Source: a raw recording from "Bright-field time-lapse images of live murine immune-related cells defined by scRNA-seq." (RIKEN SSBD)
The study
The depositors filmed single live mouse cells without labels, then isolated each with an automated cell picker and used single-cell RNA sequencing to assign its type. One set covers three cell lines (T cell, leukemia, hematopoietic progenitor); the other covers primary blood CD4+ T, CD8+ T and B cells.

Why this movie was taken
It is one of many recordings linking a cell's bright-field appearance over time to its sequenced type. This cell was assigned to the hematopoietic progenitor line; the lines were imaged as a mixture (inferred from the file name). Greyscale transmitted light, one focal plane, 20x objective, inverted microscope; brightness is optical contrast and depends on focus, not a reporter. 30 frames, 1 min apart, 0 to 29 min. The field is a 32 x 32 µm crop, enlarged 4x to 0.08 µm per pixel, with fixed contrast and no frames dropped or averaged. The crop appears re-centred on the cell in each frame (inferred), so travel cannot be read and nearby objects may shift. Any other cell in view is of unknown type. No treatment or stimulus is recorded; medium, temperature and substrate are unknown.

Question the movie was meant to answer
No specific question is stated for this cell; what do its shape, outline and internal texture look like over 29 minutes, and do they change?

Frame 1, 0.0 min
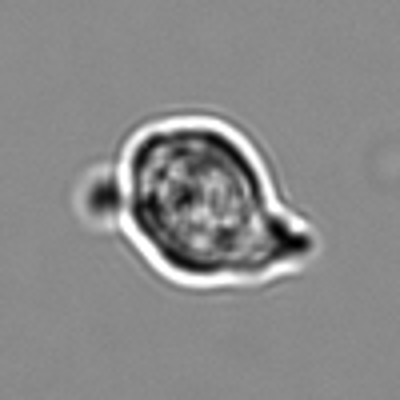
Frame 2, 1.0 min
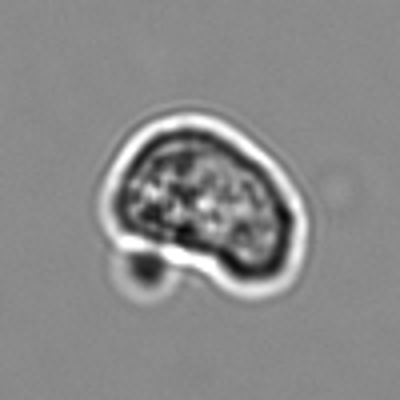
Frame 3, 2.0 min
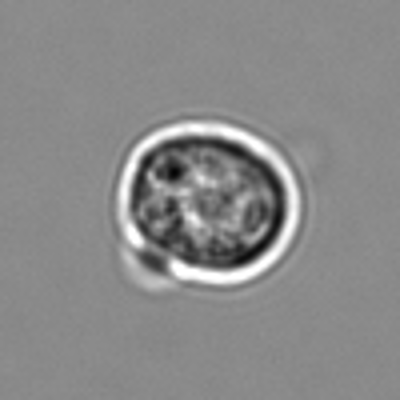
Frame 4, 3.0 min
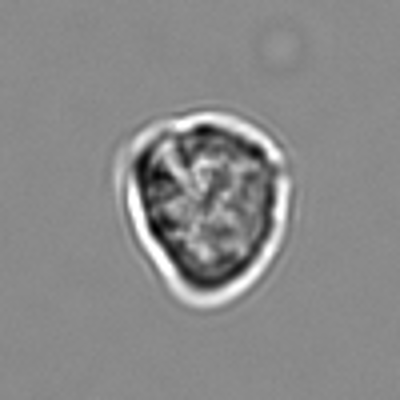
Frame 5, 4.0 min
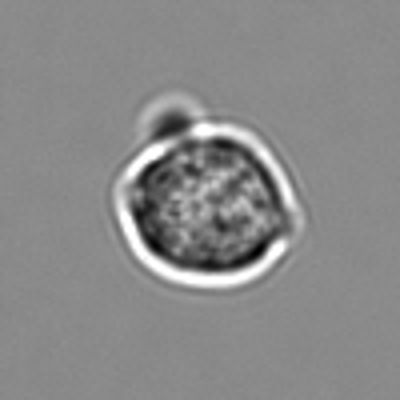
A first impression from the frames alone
A background speck may reveal hidden travel and suggests the protruding end leads. Frames: a faint ringed speck separate from the cell appears at 0, 1, 2 and 3 min. In the crop it shifts by roughly 4, 4 and 9 µm per step (my rough estimates), first toward the cell and then mainly away from the direction the taper points at 3 min. Inference: if it is one stationary speck and the crop follows the cell, the cell moved the opposite way. That is roughly toward the projection at 0 min, the lobe at 1 min and the taper at 3 min. The tapered end would then be a front at that time, and the shape cycles would be part of locomotion. The notes called this object a drifting particle and travel unreadable. A floating speck, flow or different specks would undo this.

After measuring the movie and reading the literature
A cell's hidden journey recovered from background texture
Although the movie was cropped to keep one blood-progenitor-line cell centred, faint fixed background texture shows that it moved about 170 micrometres across the image frame in 29 minutes, usually with its pointed end ahead and its knob behind; this front-and-back pattern was found in this one cell only.

What cannot be tested comes first: without uncropped images, the fixed background cannot be assigned to dish or camera, and active crawling cannot be separated fully from flow. The leading-end result rests on one cell of six movies.

The first reader suspected that a faint speck sliding through a cell-centred crop betrayed the cell's own travel. The speck is real, a ringed disc in frames 1, 2 and 4, half hidden in frame 3. As an independent reference I registered the faint texture of the empty background. It gave a clear displacement in 29 of 29 steps, closing over two steps in 27 of 28; fine texture alone worked in only 13 of 29. The texture predicts the speck's place in frames 1 and 2 to within about one native pixel. The speck is one object fixed in that frame.

In that frame the cell travelled 172 µm net at about 7 µm/min, with a detour at 14-16 min. A T-cell-line movie moved 2.6 µm net.

The pointed or filament-tipped end lay forward of the next step in 26 of 27 hand-marked frames and the knob rearward in 27 of 28. An automatic marking gave 25 of 25 and 24 of 25, though its search partly builds in the first. Much of this is a shared lasting bias: the knob's alignment with the next step is within the circular-shift range. The stronger test uses only movement sideways to the mean heading. There the pole follows the next step at r = 0.63 by hand and 0.66 automatically, beyond every circular shift. I do not claim that the pole turns first or the knob later: the bootstrap mostly includes zero.

Other movies temper this. Travel is recoverable in 5 of 5, but a leading projection was shown in none; the simple outline test used there was not adequate. Three of four progenitor movies head in similar directions, so flow may contribute.

Processing could not easily create the result. Cropping and re-centring hide travel; enlargement and fixed contrast add no common shift, no frames were averaged, and a pattern fixed to the crop or codec would peak at zero shift, which it did not.

Nothing of this is in the record, and no source paper was found. A leading edge and trailing uropod are known in human progenitors (PMC2794375). What remains new is the recovered path and this single measured cell.

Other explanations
1. Carriage by flow or dish tilt, wholly or partly (about 23%). For: headings 48, 63 and 40° in three progenitor movies, resultants 0.83-0.98; plate13_56 reaches about 25 µm/min by the stricter filter; if the particles in frames 7 and 8 were one object it would have moved about 30 µm/min at about 54° (inference; they look different). Against: no consistent correlation of velocities between movies, which may be different sessions; plate1_95 nearly stops at step 9; steady flow does not predict shape-heading coupling sideways to the mean (r 0.63-0.66). Flow plus crawling remains open.
2. Stage or camera-frame drift (about 5%). Subpixel and cross-movie tests did not discriminate. Against: irregular turning motion, and 2.6 µm net in the control, whose session is unknown.
3. Drifting or different specks (under 2%). Agreement with independent texture in frames 1, 2 and 4 is against it.
4. The knob is carried debris or another cell marking the rear. Not excluded; compatible with the pointed end leading.
5. Shared constant bias of shape and heading. Explains much of the raw alignment (permuted cosine 0.57; knob-next inside the shift range) but not the pole's sideways coupling (0 of 26 and 0 of 24 shifts).

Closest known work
Nearest opened: PMC2794375 (passages): cultured human CD34+ haematopoietic cells polarise into a leading edge and trailing uropod, followed live with flotillin-2-GFP. Same: front/rear axis in migrating progenitors. Differs: human primary cells with a marker; passages seen give no axis-versus-heading measurement.
PMC7010256 (opened, passages): bright-field and time-lapse of human CLL cells; polarised cells migrate faster and further than round ones; says HSPCs must form a leading edge and uropod to migrate. Differs: leukaemia cells, manual tracks.
PMC11355451 (abstract only): fiducial-free alignment to correct stage drift; related idea, different use.
PMC2808253 (abstract only): T cells with front lamellipodium and rear uropod.
Left as new: recovery of the removed travel from these centred crops, and one mouse progenitor-line cell measured this way.

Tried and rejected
Speck detector noisy. Centre-ring template locked on the halo in frame 3. High-pass registration 13/29. Subpixel closure -0.29 and 0.60 and cross-movie mosaic peaks barely above runner-up could not separate camera from dish texture. First mosaic failed on an array error, redrawn. Frame-7 particle not fixed: nothing visible at its predicted place in frame 6. plate1_95 neighbour clipped and steps slow: weak flow test. Frame-order permutation ignores persistence, so circular shifts are preferred; seven lags were scanned per feature. The earlier claim that pole leads and knob lags in time is withdrawn after the bootstrap, and the farthest-point test in other movies was uninformative.

